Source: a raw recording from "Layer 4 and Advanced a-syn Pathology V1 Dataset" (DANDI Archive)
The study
Alpha-synuclein preformed fibrils, which seed Lewy-like aggregates, were injected into mouse primary visual cortex (V1), and neuronal calcium was imaged there in vivo: in layer 4 at 3-6 months after injection, and in a second mouse line at a later stage of pathology.

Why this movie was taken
It is one of many recordings made to follow V1 activity, not chosen for its content. It shows live Scnn1a-Cre:GCaMP8s mouse 1965, 5 months after injection; the file does not say whether it received fibrils or was a control. The run is labelled DG, read as drifting gratings; stimulus times are not stored. Two-photon imaging of GCaMP8s, targeted mainly to layer 4 excitatory neurons; it brightens when they fire and does not label aggregates. Left: fluorescence, fixed contrast. Right: same field, dF/F above each pixel's 30th percentile in this clip, 0% (black) to +105% (white); decreases below baseline are not shown, fine speckle is noise and embossed edges are tissue motion. Raw rate 10 Hz, 4 frames averaged, so 0.4 s per frame; 150 frames, 0-59.6 s, cut from a 1500-frame run. Rigidly aligned, lightly smoothed; bleaching uncorrected. Scale and depth not recorded; orientation may be rotated or mirrored.

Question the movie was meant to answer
Which cells, if any, change in fluorescence during the run, when, and are changes shared between cells or separate?

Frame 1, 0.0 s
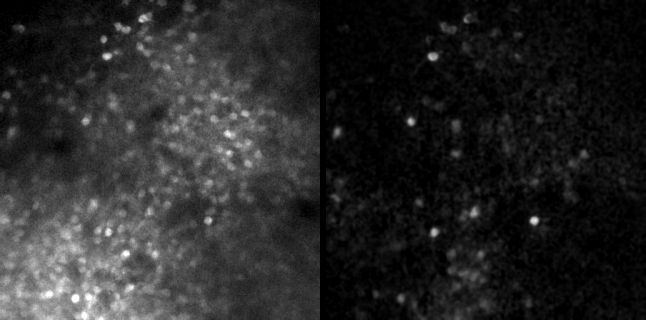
Layer 4 excitatory neurons of mouse V1 are the main population here; they receive visual input from the thalamus, excite one another and pass activity to the upper layers, while inhibitory neurons, unlabelled here, normally keep their firing sparse. When one of these cells fires, calcium enters through voltage-gated channels and GCaMP8s brightens, then dims as calcium is pumped out and buffered. Drifting gratings normally recruit different subsets according to orientation and direction. The wider study asks whether seeded alpha-synuclein pathology alters such activity, but this mouse's treatment is not given and aggregates are not labelled.

At the start, the network is sparsely active: about half a dozen somata stand well above their own baselines, scattered among many labelled neighbours that stay near theirs. One active cell near the top also shows a faint, thin process, probably a dendrite carrying the same calcium rise. A looser group in the lower part of the field is weakly raised, which could be modest firing or out-of-focus neuropil. Resting brightness is a poor guide to activity, since many of the brightest somata show little dF/F; it also reflects expression and focus. The dark gaps are probably blood vessels. One frame cannot show whether these cells fired together or are decaying from separate earlier events.

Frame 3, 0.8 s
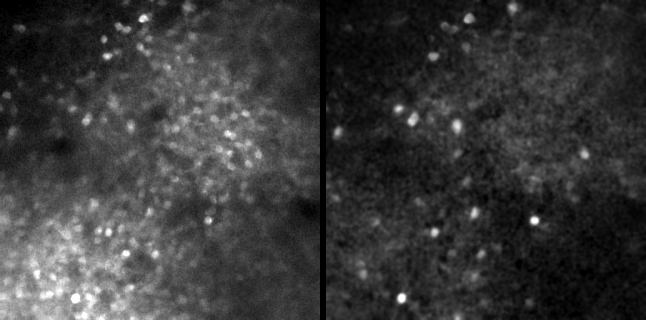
The network's activity is now spreading to more cells, but they join at staggered times. The cell near the lower edge and one near the top brighten by 0.4 s; the lower cell keeps climbing to 0.8 s. A cell left of centre rises in steps across all three frames, which suggests continued spiking that adds calcium faster than the cell clears it. By 0.8 s another soma appears beside an already active neighbour, and one more at the top edge. Meanwhile the upper cell with the faint process dims, probably because its firing has slowed, while the cell right of centre stays high.

A weak, diffuse rise also spreads through the upper-right tissue by 0.8 s without matching bright somata. This could be shared activity in dendrites and axons, perhaps from common visual or arousal-related input, but somata there also look softer, so a small focus shift could contribute. So far, somatic signals are largely separate, with a possible shared background.

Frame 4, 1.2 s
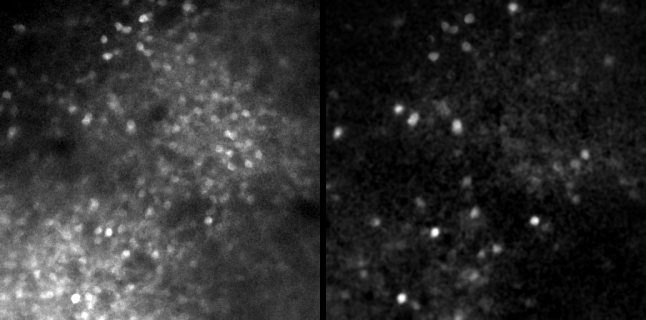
The diffuse rise over the upper-right tissue largely collapses within 0.4 s, while the active somata to its left hold their signal. The somata inside that haze kept their own brightness above their surroundings at its peak, so light was added to the tissue more than focus was lost. Brief shared calcium entry in dendrites and axons is therefore the better explanation; GCaMP8s can follow it, with a half-decay of about 200 ms in mouse brain [PMC10060165]. The rise was also stronger in the upper half of the field than the lower, as expected of regional input.

Individual neurons continue on separate courses. One in the lower-left part of the field brightens further, consistent with ongoing spiking, while a cell near the top that was strong at 0.8 s fades, probably because its firing has slowed. The left-hand group stays high, so its firing probably continues. Two faint somata emerge beside the active cell on the right; they may be starting to fire together, or the fading haze may simply have uncovered them. The clearest changes are therefore cell-specific, on top of a brief shared background event.

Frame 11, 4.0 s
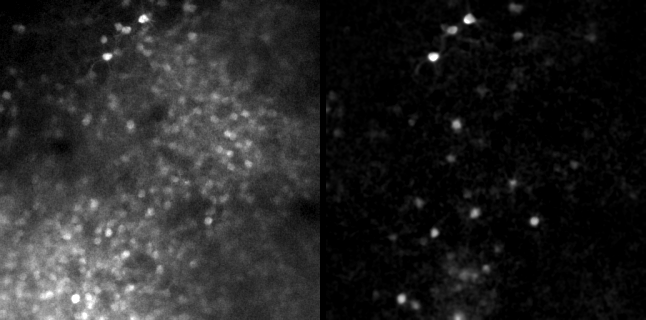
The early active group is falling quiet while a different set of neurons takes over. The left-hand somata lose most of their signal between about 2 and 4 s, and the cell right of centre falls more slowly, consistent with reduced firing as calcium is cleared. The faint cells on the right stay visible to 2.4 s and then fade together, which favours a brief, weak shared response, although residual haze persists around them.

The clearest new event comes at 4.0 s: two neurons near the top brighten sharply within one 0.4 s step, with a weaker rise in a cell between them. The lower of the pair had already risen around 1.6-2.4 s and partly decayed, so this is a second burst. Thin processes light up around them, probably dendrites invaded by back-propagating spikes. Common input or mutual excitation could synchronise this small group; one coincidence cannot separate these from chance. The rest of the field does not join in, so this is local co-activity rather than a network-wide event.

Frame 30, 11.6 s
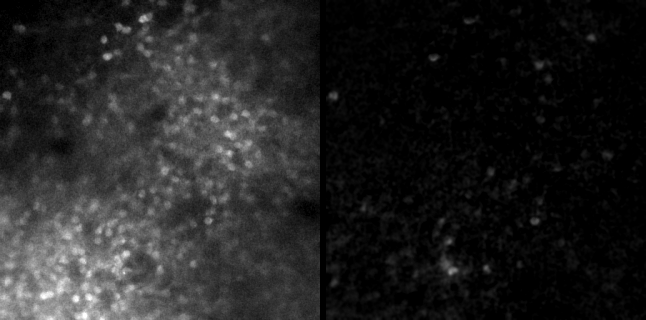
The active network winds down to near silence, but cell by cell and not smoothly. The pair near the top and the cell between them are strong to 5.2 s, sink to a low around 6.8 s, then rise again together to about 8.0-8.4 s before almost reaching baseline by 10.4 s. GCaMP8s halves within about 200 ms in mouse brain [PMC10060165], so this second hump needs renewed firing. All three cells sharing it makes common input or coupling more likely than a single chance coincidence at 4.0 s. Most mid-field somata fade by 6.4 s, while one right of centre stays high until about 8 s.

Two other central neurons take turns, one peaking near 7.2 s and the other near 8.0 s, and both fade. By 11.6 s only weak, scattered signals appear, including a small lower cluster and a soma at the left edge; thin rims on the former top pair are probably motion. The faint background is raised around 7.2-8.4 s, sinks to 10.4 s and partly returns by 11.6 s. It falls much more in some regions than in others, which suits shared neuropil activity sinking with the cells better than a uniform loss of brightness.

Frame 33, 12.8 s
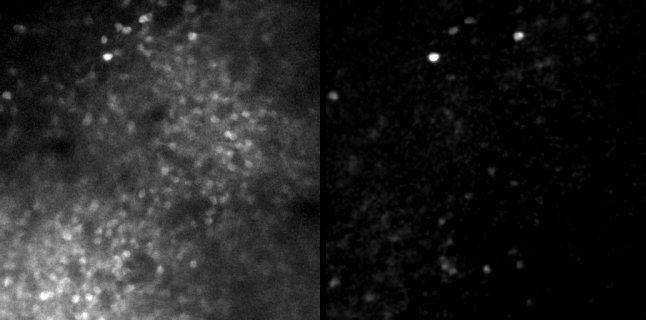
A single neuron near the top breaks the lull with a strong burst. It is the lower of the pair that fired at 4.0 s. Its soma jumps within one 0.4 s step at 12.0 s and reaches the display ceiling by 12.4 s, so any further climb is hidden. A thin curved process beside it, probably its dendrite, is lit at 12.0-12.4 s but has nearly faded by 12.8 s while the soma stays bright. Thin dendrites usually clear calcium faster than somata, so spiking may already be slowing.

Its former partner and the cell between them rise only weakly and are dimming by 12.8 s, so the 4.0 s coincidence does not reflect tight, obligatory coupling. Instead, a separate neuron to the right climbs more gradually from 12.0 s and stays high; shared input with different response strengths or chance overlap could explain this. The left-edge soma remains active while the lower cluster fades. Faint background shifts between patches without matching somatic recruitment, so activity remains sparse and largely cell-specific.

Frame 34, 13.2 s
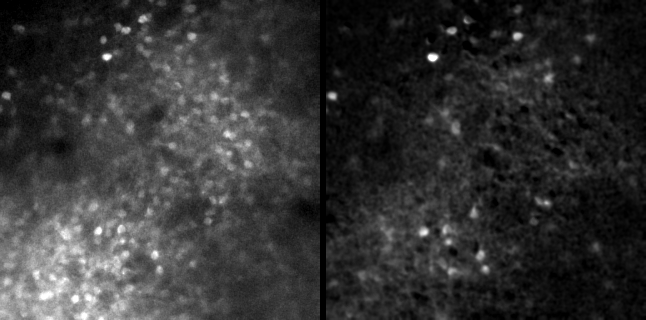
A scattered group of neurons, mostly in the lower part of the field, switches on together within one 0.4 s step while diffuse signal rises through the whole field. About six lower somata stand out, the strongest in raw fluorescence too. One has a tapered end, perhaps the base of a dendrite. Shared visual or arousal-related drive could recruit them together: in mouse V1, neuropil responds to gratings and its fluctuations are coherent over at least 200 um [PMC5519560].

The tissue moves in the same step: embossed edges cross the upper-right region and dark spots open beside the newly bright cells. A focus shift could bring cells into view without firing, so it may inflate some of them. It is unlikely to explain most of the change, because nearly all resting somata keep their contrast and the background rises about 15% in every quarter of the field. If the mouse moved, motion and real arousal-linked firing could coincide.

The bursting cell near the top stays at the display ceiling and the left-edge soma stays high, so their earlier activity continues through the disturbance.

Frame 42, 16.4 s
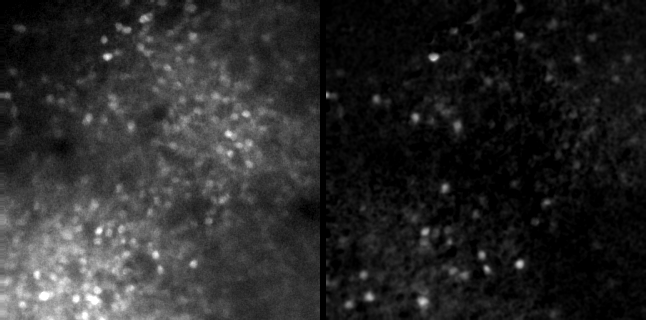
The lower neurons were firing, not just moving into focus: most of the group that appeared at 13.2 s stays raised to about 15.2 s, outlasting that shift, so my last note's focus explanation can cover only part of it. The group also grows by staggered recruitment. A soma above it emerges at 13.6 s and peaks at 15.2 s, the tapered cell peaks around 14.4-14.8 s, and a lower-left neuron jumps to near the display ceiling by 14.4 s and then fades. Shared drive lasting a couple of seconds, perhaps a grating, with each cell responding at its own time, would fit; stimulus times are unknown.

By 16.0 s many of these cells are weakening while one at the group's right side reaches its strongest, so activity passes between cells. Left-of-centre neurons also switch on in turn, and the top burster declines after 13.6 s. The further dimming at 16.4 s coincides with a field-wide background drop and a sideways tissue shift, which also clips the left-edge soma, so it overstates the quieting.

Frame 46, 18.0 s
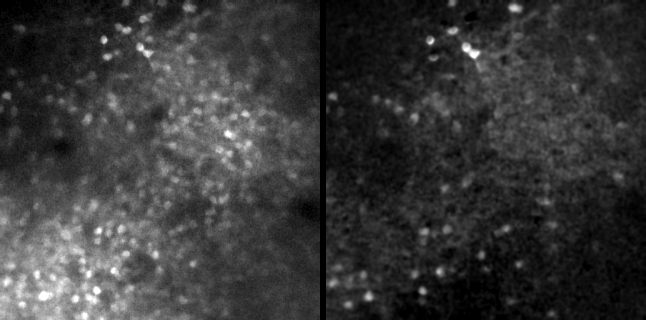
The network passes activity from the lower field to a new group near the top. Most lower neurons keep fading to 17.2 s, but one brightens at 16.8-17.2 s as the soma directly beneath it dims, then also weakens. Near the top, two adjoining neurons are barely visible at 17.2 s, rise by 17.6 s and approach the display ceiling at 18.0 s, so calcium is probably still building during a burst. A thin process below them lights at 18.0 s, probably a dendrite. A cell to their left and one at the top edge join, while a nearby soma, still bright at 16.4 s, fades.

The upper-right tissue brightens diffusely over the same two steps, with small dark gaps and few matching somata. Somata there stay distinct, and the rise is more than twice as large as in the lower-left tissue, so shared input to dendrites and axons is a better explanation than blur or a uniform brightness change. The left-edge soma shifts back into view and several lower-left cells reappear, so returning tissue position contributes there.

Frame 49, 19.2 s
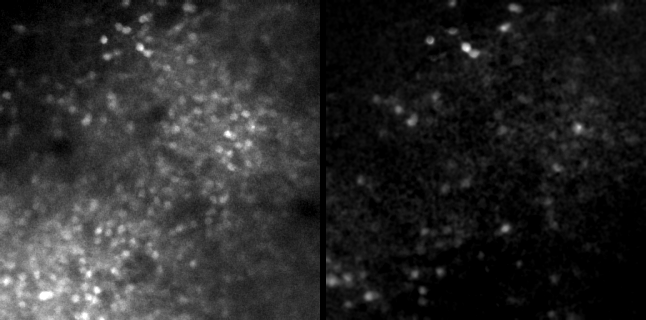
The adjoining pair near the top now separates: the upper neuron holds at or near the display ceiling to 18.8 s and only starts to dim at 19.2 s, while the lower one weakens from 18.4 s. The lower cell's thin process is faint at 18.4 s and gone by 18.8 s, ahead of its soma, as expected if its burst was brief and the dendrite cleared calcium first. The two probably shared an onset, but not the length of their firing.

Recruitment elsewhere stays staggered. Left-of-centre neurons strengthen at 18.4-18.8 s, then ease; one lower neuron switches on at 18.0-18.4 s and persists. At 19.2 s a soma near the top and another on the right brighten against a falling background, so these are probably new bursts.

The diffuse upper-right signal sinks stepwise over 1.2 s while somata stay distinct, which fits fading shared neuropil input. The background falls in the lower field too, but by roughly a third to a half less, so the quieting looks field-wide with a regional peak. It also exaggerates the somatic fading.

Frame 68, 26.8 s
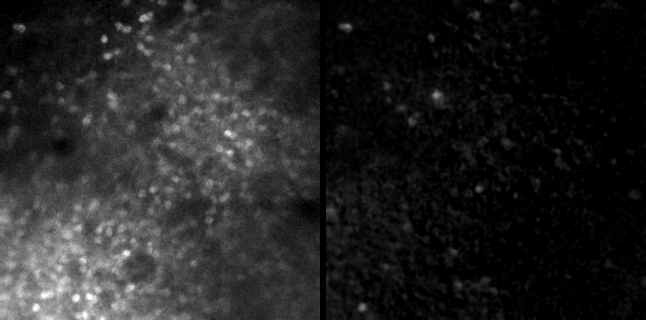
The network falls quiet, restarts with a partly different set of neurons, then quiets again. The top pair declines by 20.4 s and is nearly at baseline by 21.2-21.6 s, when only faint somata remain. The background sinks with it, more in the upper half of the field than the lower, so shared neuropil activity probably fell as firing slowed.

Activity returns at 22.0 s, when a lower left-of-centre neuron and two others right of centre brighten in one step, and it peaks at 22.8 s as the background surges across the field. The two left-of-centre cells that strengthened around 18.4-18.8 s rise strongly together again. Repeated co-activation favours shared input or coupling over chance, though their decay differs slightly: by 25.6 s the lower one outlasts the upper. A central neuron is bright at 22.4-22.8 s, dips, and is bright again around 24.4-25.2 s, so its firing probably came in two bouts.

At 26.8 s a soma right of the left-of-centre pair brightens with a soft halo, perhaps its proximal dendrites or out-of-focus light, and separate cells rise near the upper-left and lower edges. These look like individual bursts, while fine embossed texture elsewhere reflects motion.

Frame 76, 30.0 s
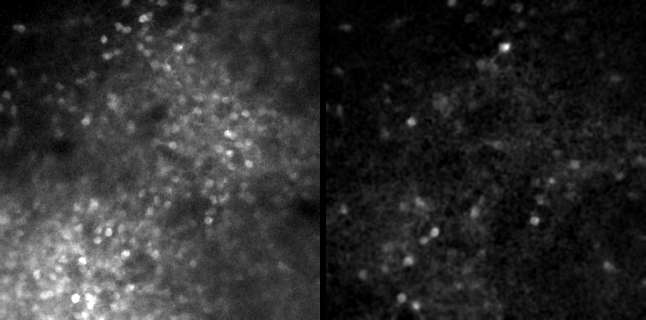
The network drops to its quietest point since the 21 s lull, then restarts with scattered recruitment. The haloed neuron is still active at 27.2 s but has faded by 28.0 s, as one lower neuron switches on. That neuron stays raised through 28.8 s, when nearly every other signal vanishes. The tissue background sinks in the same step and deepens the lull; the surviving soma suggests strong local firing.

At 29.2 s the background jumps back by about a fifth in one step, by different amounts in different regions and with no lasting change in tissue structure, so shared neuropil input is the likeliest cause. A left-of-centre neuron and the soma right of centre become active with it. By 30.0 s several lower neurons brighten within one step, including one directly beside the earlier survivor, which is now dimming. Near the top, a cell only weakly raised at 29.6 s bursts, and a thin process lights below it, probably a dendrite. Background hardly changes in this later step, so the cells are firing on their own account. Shared visual or arousal-related drive could recruit them, but their differing onsets and the survivor's opposite change show that it does not set them all together.

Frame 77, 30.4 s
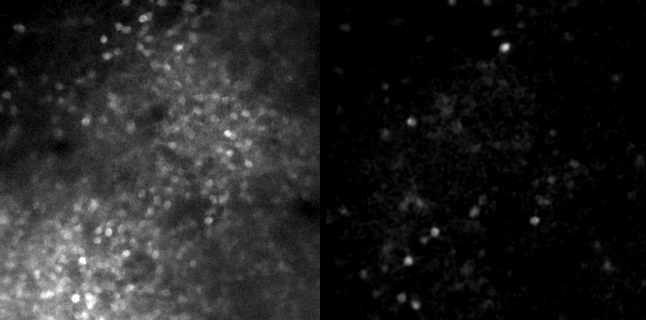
The neurons recruited at 30.0 s keep much of their calcium while the tissue around them dims, which supports real firing. The top burster, the left-of-centre cell, the soma right of centre and two lower neurons still stand out against a much darker background, and one of those lower cells holds its level especially well. The earlier survivor keeps fading beside its still-active neighbour, so the adjoining cells remain on separate courses.

The thin process below the top burster disappears while its soma stays bright, as in earlier bursts near the top and as expected if a thin dendrite clears calcium first. A central neuron with a faint process also fades, probably after a brief response. The background falls by about a tenth over the whole field in one step. Neuropil in mouse V1 can fluctuate coherently across the cortical surface [PMC5519560], so a shared fall in dendritic and axonal activity fits; this broad dimming exaggerates both fades. No clearly new neuron joins.

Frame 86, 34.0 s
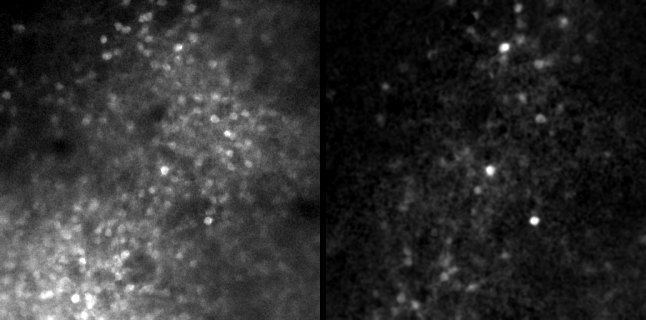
The network swaps its active cells again. The lower neurons recruited at 30.0 s lose most of their signal by 31.2-31.6 s, probably as firing slows and calcium clears. A neuron in the dense right-hand group is bright at 31.2 s, weaker by 31.6 s and mostly faded by 32.0-32.4 s, consistent with a brief burst. By contrast, the soma right of centre, which was fading, jumps at 32.0 s and is bright at every later view, even through the 32.8 s background drop; repeated firing is more likely than slow clearance.

The top neuron, down to about a third of the display range at 32.8 s, bursts again by 33.6 s. A central neuron is faint then and reaches the display ceiling at 34.0 s, also standing out in raw fluorescence, while the cell just below it dims. That opposite change supports cell-specific firing. The diffuse rise in this last step comes without measurable tissue movement and is uneven between regions, so shared neuropil input is its most likely source.

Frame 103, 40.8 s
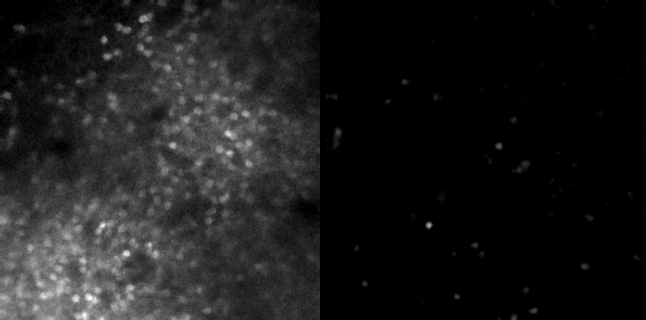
The active set turns over almost completely, though a change of imaging plane takes part from 36.4 s. The central neuron and the soma right of centre stay bright at 35.2 s, after another neuron near the top joins by 34.4 s. The central cell has weakened by 36.4 s, as expected if firing slows, while two lower neurons brighten at 36.0 s, before the tissue texture changes.

A central soma with a short process, probably its proximal dendrite, then switches on in one step at 36.8 s, dips and strengthens again to 38.8-39.2 s. Its arrival coincides with the texture change, but the second rise supports firing. The earlier central cell and the soma right of centre fade over several steps to 37.6 s as embossed texture sweeps the tissue, and other somata appear, including an elongated left-edge pair by 38.0 s. Several remain through 39.6 s, suggesting a lasting focus change, so disappearance alone does not prove silence. A lower left-of-centre neuron, modest at 37.6 s, is strongest around 38.4-40.4 s.

At 40.8 s the background falls across the field and raw fluorescence dims too. The fall is almost three times deeper in some regions than in others, which suits a broad drop in neuropil activity, though the unsettled focus may add to it. The left-of-centre and central cells still stand out, so their calcium probably remains raised.

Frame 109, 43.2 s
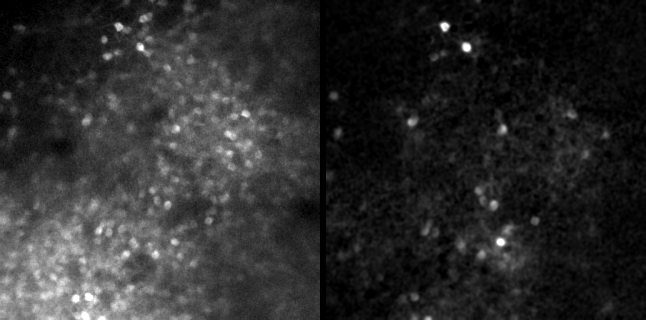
A new set of neurons starts firing from near silence, first in the lower field and then near the top. The lull lasts to 41.6 s, with the background still depressed across the field. As it recovers, one lower neuron emerges at 42.0 s and climbs in steps to the display ceiling by 43.2 s, as expected if continued spiking adds calcium faster than it clears. Neighbouring somata join around 42.4 s, and a diffuse patch grows below the burster from 42.8 s, perhaps local dendrites and axons or out-of-focus cells.

Two neurons near the top jump together at 42.8 s and stay bright, the lower with a thin process, probably a dendrite. They are not the cells that fired together at 4.0 s. The lower one is the upper member of the adjoining pair that burst at 18.0 s, when its present partner stayed quiet, so cells here join different partners at different times. Shared input that varies from moment to moment would fit.

The earlier lower left-of-centre neuron smears and is lost as the tissue shifts around 41.6-42.0 s, so its silence is uncertain. Returning focus probably helps weaker cells appear, but the selective, sustained rises support firing.

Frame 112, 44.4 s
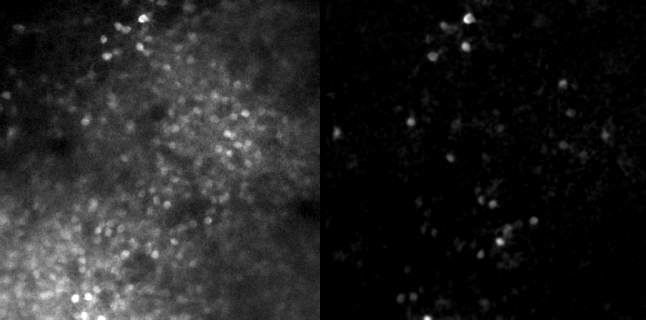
The top group changes membership: the two neurons that brightened together at 42.8 s now separate as neighbours take over. The upper-left one fades quickly from 43.6 s and is only weakly raised by 44.4 s, while the lower stays bright and declines slowly, so they probably shared an onset but not the length of their firing. A cell at the top edge emerges at 44.0 s and climbs to about +80% by 44.4 s, standing out in raw fluorescence too, and a neuron to its lower left makes a smaller rise over the same steps. These two are the pair that fired together at 4.0 s, so their joint activity returns, though unequally. A soma on the right also brightens. These rises against a falling background are best explained by new firing.

In the lower field, the burster eases from the ceiling and the diffuse patch beneath it shrinks, as expected if local firing slows. Its neighbour to the upper right strengthens to 44.0 s, so recruitment stays staggered. The background drops across the field at 44.0 s without a change in tissue structure, so neuropil activity probably falls, which exaggerates these fades.

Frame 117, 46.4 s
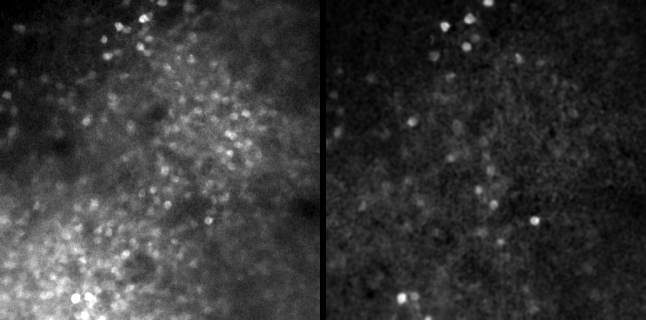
Neurons across the field start new bursts at separate times while the earlier group winds down. The clearest handover is near the top: the cell that peaked around 44.4-44.8 s declines as another at the very edge of the field climbs to near the display ceiling by 45.6 s. A central soma strengthens in steps from 44.8 to 46.0 s. Both rise while the background stays low to 45.6 s, so new firing is the best explanation. The lower burster keeps fading, as expected if its spiking slows and calcium clears.

From 46.0 s, three distant neurons brighten together: one near the top, one lower right of centre and one near the lower edge, whose adjoining cell rises less. The top one is the upper-left member of the 42.8 s pair, and its partner rises with it. The background climbs by about a quarter over the same two steps, in every region and with the tissue structure unchanged, so shared drive to both cells and neuropil is likely. In mouse V1, locomotion during visual stimulation raises activity in layer 4 as in layer 2/3 [PMC5030095], but behaviour is not recorded here. The three cells rise far more than their surroundings, and the central and edge cells weaken by 46.4 s despite the lift.

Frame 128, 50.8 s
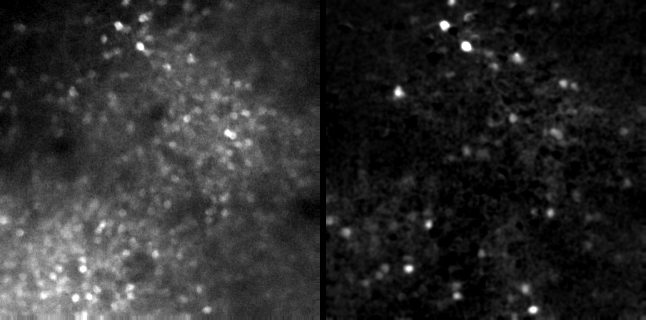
The imaging plane changes at about 47 s, and then the top pair that co-fired at 42.8 s bursts together again. At 46.8-47.2 s the tissue texture changes, dark gaps open and more resting somata lose contrast, rising to roughly one in eight by 50 s. In that step the soma lower right of centre weakens as a different one appears beside it, and two central somata and a lower-edge cell come up. Several cells last seen during the 37-40 s focus change return as well. This handover therefore mixes focus with firing; one of the central somata peaks at 47.6 s and fades over 2 s, which supports a real burst there.

Both members of the top pair were already in view before the shift, so their burst is firmer. The lower is modestly raised and the upper faint at 49.2 s; the lower leads at 49.6 s and both are near or at the ceiling from 50.0 to 50.8 s. Repeated joint rises strengthen the case for shared input.

Several right-hand neurons take over meanwhile, and an elongated one, perhaps two adjoining cells, peaks around 50.0 s. At 48.8 s a thin process lights between two top-edge spots and is gone by 49.2 s, probably a dendrite. At 50.8 s an upper-left neuron and a lower-edge cell brighten against a falling background, so new firing is likely.

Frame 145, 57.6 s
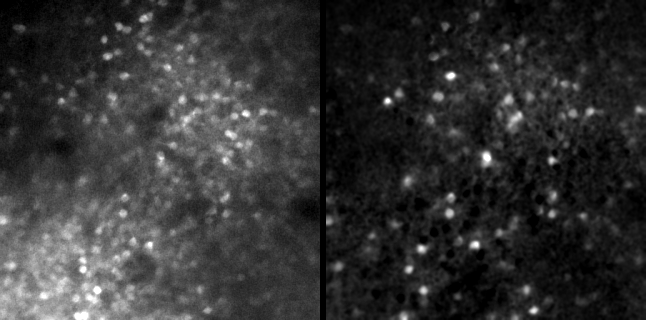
The top pair fires on through the start of this interval and then separates in the same order as after 42.8 s. Both stay bright to 53.2 s, but the upper neuron falls below half of the display range by 54.4 s while the lower still holds about 70%. This repeated mismatch suggests joint recruitment, with each cell setting its own firing duration.

Other cells take over in turn. Two stacked neurons right of centre peak around 52.0 s. At 52.8-53.2 s a lower neuron reaches the display ceiling although the background is falling, so new firing is likely; it stays high beyond 56.4 s. A row of right-hand somata is active from about 52.0 to 55.2 s, and a left-of-centre cell climbs to 56.4 s.

At 57.6 s a central neuron flares to the ceiling and about twenty tracked cells brighten in the same step, the largest joint recruitment so far. Shared drive is plausible, because this is about twice the largest coincidence expected if the cells fired independently. However, dark spots spread across the lower field and tissue structure changes in the same moments, so a focus shift probably brings some of these cells into view.

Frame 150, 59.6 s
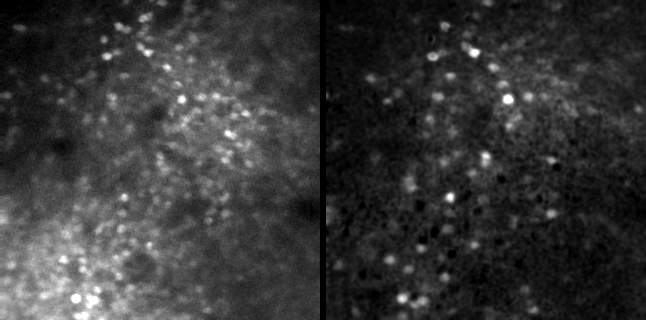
The central neuron's 57.6 s flare was real firing: it stays near the ceiling to 58.4 s and then loses almost half its raw rise by the end, as expected when spiking slows. Most of the cells that brightened with it also stay raised for at least 0.8 s, with differing peaks and decays, so focus explains only part of that group.

New bursts start in turn: a neuron right of centre in the upper field, already climbing at 57.6 s, reaches the ceiling at 58.0 s and holds to the end. One near the top, the lower of the adjoining pair that burst at 18.0 s, starts at 58.4 s and peaks at 58.8 s, when a cell far away in the lower left jumps too. Tissue shifts in that same step, streaking the upper right and confusing weaker cells, including the elongated one, but the two bursters remain bright as the streaking subsides.

The clip ends busier than it began. Individual courses differ, but cells tend to start in clusters, and more are active when the diffuse background is high, so a shared modulation lies over the separate bursts. No event recruits most cells. Without stimulus times, behaviour or treatment, neither gratings, arousal nor pathology can be assigned as the cause.

